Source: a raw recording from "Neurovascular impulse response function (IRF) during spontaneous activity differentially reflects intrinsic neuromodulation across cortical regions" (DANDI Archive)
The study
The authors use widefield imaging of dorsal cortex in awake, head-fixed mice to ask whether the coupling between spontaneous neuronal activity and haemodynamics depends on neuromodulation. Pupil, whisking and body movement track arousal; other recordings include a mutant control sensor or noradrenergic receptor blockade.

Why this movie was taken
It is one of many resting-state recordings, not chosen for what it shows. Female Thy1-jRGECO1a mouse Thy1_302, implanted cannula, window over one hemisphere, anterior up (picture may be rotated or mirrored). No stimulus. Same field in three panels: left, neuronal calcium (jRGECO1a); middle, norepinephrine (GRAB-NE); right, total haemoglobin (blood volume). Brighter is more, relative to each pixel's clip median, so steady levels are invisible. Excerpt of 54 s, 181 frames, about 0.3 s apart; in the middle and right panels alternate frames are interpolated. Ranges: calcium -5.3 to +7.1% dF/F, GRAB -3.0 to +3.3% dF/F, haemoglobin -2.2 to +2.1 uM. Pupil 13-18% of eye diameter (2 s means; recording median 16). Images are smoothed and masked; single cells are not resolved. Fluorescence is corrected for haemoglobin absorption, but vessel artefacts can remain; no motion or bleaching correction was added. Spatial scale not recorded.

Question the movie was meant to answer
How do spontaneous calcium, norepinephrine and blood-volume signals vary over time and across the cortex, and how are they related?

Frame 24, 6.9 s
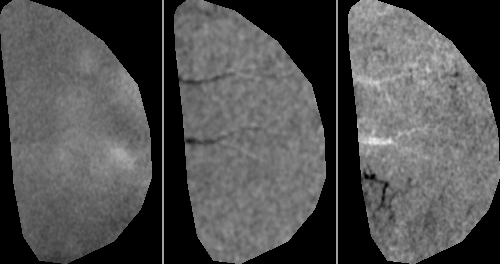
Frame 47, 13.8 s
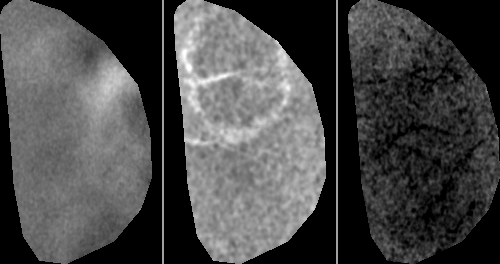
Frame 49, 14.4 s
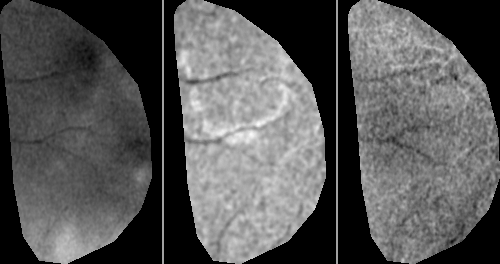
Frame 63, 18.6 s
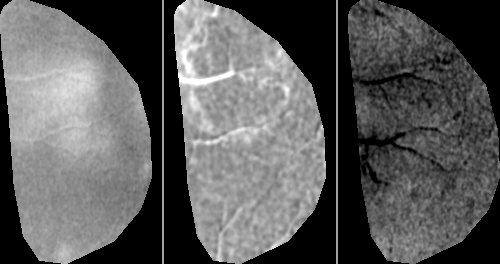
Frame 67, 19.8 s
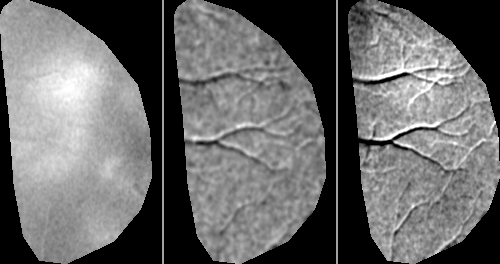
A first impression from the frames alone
One posteromedial vessel tree repeatedly loses blood within a few seconds of broad cortical activation. Seen: the same branches show a deficit along their length at 6.9 and 7.5, 18.3 and 18.6, 35.4 and 36.9, and 43.2 and 43.8 s, with a weak remnant at 44.7 s. At 6.9, 7.5 and 36.9 s most of the hemisphere is near its median, so the global swing does not explain every case. Broad calcium rises occur at 4.5, 33.3 and 42.3 s, about 1 to 2.5 s before three of them; the 18.3 s deficit instead begins during a building bout. Inference: a particular pial arterial tree may constrict with arousal or network activation. The notes take up these episodes singly and often favour movement, but recurrence over seconds in one tree merits testing.

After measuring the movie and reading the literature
One surface vessel tree repeatedly loses blood
In a resting mouse, one small branching vessel on the brain surface lost blood four times in 54 seconds, usually starting in its fine branches and ending in its trunk, and we found no reliable link to nearby nerve-cell activity, though few events could be tested.

What could not be established comes first. The trigger is unknown, vessel diameter was not measured, the blockade movie is uninformative, and the source paper and the two closest papers could not be read.

What is seen: one branching vessel in the posteromedial corner loses blood volume in four of four claimed episodes, 0.91 to 1.36 uM below its surroundings, and stays near baseline otherwise. The same shape placed elsewhere rarely shows even one dip of 0.6 uM (44 of 3,042). A second resting run of the same mouse shows eight dips in the same tree. Evidence is therefore from one tree in one mouse. Brain displacement is somewhat raised in all four events, but the branch darkens along its centre, unlike the two-sided veins, and vein motion is not time-locked over nine events.

The frames suggest an addition: dips start in the fine branches and end in the trunk. With the hemisphere-wide swing removed, the order of dip minima is negative in 12 of 12 dips over both runs, and -0.85 or lower in 10. Checks narrow this. The measure leans the same way at control places (median -0.4; 9-17% reach -0.85), event 1 is weak against a local reference, and without subtraction two of the eight second-run dips reverse. I hold the upstream order as likely, not proven, and give no speed.

The first reader proposed constriction after broad cortical activation. Three of six broad calcium peaks precede a dip and three do not. Over nine of the twelve dips, calcium, norepinephrine signal and motion do not differ from shifted controls, and a calcium response function from one run fails in the other. Small rises before or at the trough remain, and power is low, so a weak link is possible. Under blockade, the registered mask shows no dip, but a shifted mask shows values to -0.80 uM, so no conclusion is drawn.

The best account is spontaneous vasomotion of one pial arterial tree, inferred from its shape and behaviour. Nearest opened work: waves along surface arteries in anaesthetised rat, largely independent of neural activity, but with the proximal branch leading, and patchy arterial vasomotion in awake mouse, citing neighbours with opposite directions. What may be new is only the dip-like form and usual upstream order in this tree. Tissue beside it shares that order in two of four events, so a tissue wave is not fully excluded. The ten-minute recordings and two-photon diameter would decide.

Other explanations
1. Constriction driven by network activation, arousal or norepinephrine (about 0.15). For: 3 of 6 broad calcium peaks are followed within about 3.5 s by a dip; smoothed calcium is slightly high (+0.35 SD) 1-2 s before the trough; GRAB-NE is slightly high (+0.32 SD) at it. Against: 3 of 6 peaks have no dip (11.4, 20.1, 48.9 s); familywise p over nine events 0.46 (local calcium), 0.55 (global calcium), 0.42 (GRAB-NE); calcium response functions fail across runs (test r -0.13 to -0.02), GRAB-NE reaches 0.11 and 0.15. Nine of the 12 dips were used; power is low. Blockade is uninformative.
2. Tissue blood-volume wave or fall in local drive, vessel following (about 0.1). For: tissue darkens in all four events and leads by 0.45-0.60 s in two. Against: tissue has the same order in only 2 of 4 events here; local minus global calcium p 0.37; vessel dip much deeper.
3. Motion or focus (about 0.05). For: displacement somewhat raised in all four events. Against: central trough, vein motion over nine events p 0.92, other vessels not sharing the dips (r -0.04 to 0.20).
4. Surgical or inflammatory enhancement of vasomotion: untested modifier; LPS does this in rat (PMC12159494).

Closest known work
Nearest opened: PMC12715225 (2025, anaesthetised rat; passages read). Same: vasomotion as a wave along surface arteries, largely independent of neural activity. Differs: about 0.1 Hz oscillation with the proximal branch leading by 0.95 s; here dips are irregular and the distal twigs usually lead.
PMC12361817 (2025, awake mouse, laser speckle; passages read). Same: transient, patchy arterial vasomotion; it cites about a third of cortical arterioles with propagating waves, and neighbours running in opposite directions. Differs: flow, wavelet power, artery-to-vein delay.
PMC12159494 (rat LPS; passages read): travelling vasomotion under inflammation.
PMC7481125 (retrograde dilation of pial arteries, awake mice): abstract only; same direction, opposite sign, evoked.
PMC11023696, PMC12096159, PMC9481242: passages read; vasomotion or arteriole control, no spontaneous upstream constriction in them.
Probably closest but not open: PMC10581232 (Munting 2023, propagating vasomotion on awake-mouse pial arterioles) and PMC11257831 (Broggini 2024).
Left as possibly new: dip-shaped events with a usual upstream order in one tree, in one mouse.

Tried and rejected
Withdrawn after checking: (a) absence under blockade, which depends on the mask position; (b) order in 'all five' events of the second run, since eight dips exist and all are now reported; (c) speeds and single-event p values from a check, because samples are 0.6 s apart and the measure is biased towards negative rho at control places; (d) tissue sharing the order in every event, true in 2 of 4.
Tested as causes without support: global swing (first two events), vein motion, calcium, whisking and body movement in the single run (p 0.12 local and 0.24 mean calcium, 0.23, 0.79; behaviour only in 2 s means). The colour lag map is not used. Other mice were screened only, not traced.
Data preparation: pixel median subtraction hides steady tone, so 'constriction' is relative to the clip's usual level; alternate HbT frames are interpolated, which smears timing but cannot create dips, and real frames alone give similar orders; black clipping flattens troughs; subtraction of the global median changes the order measure; the excerpt is 54 of 600 s.

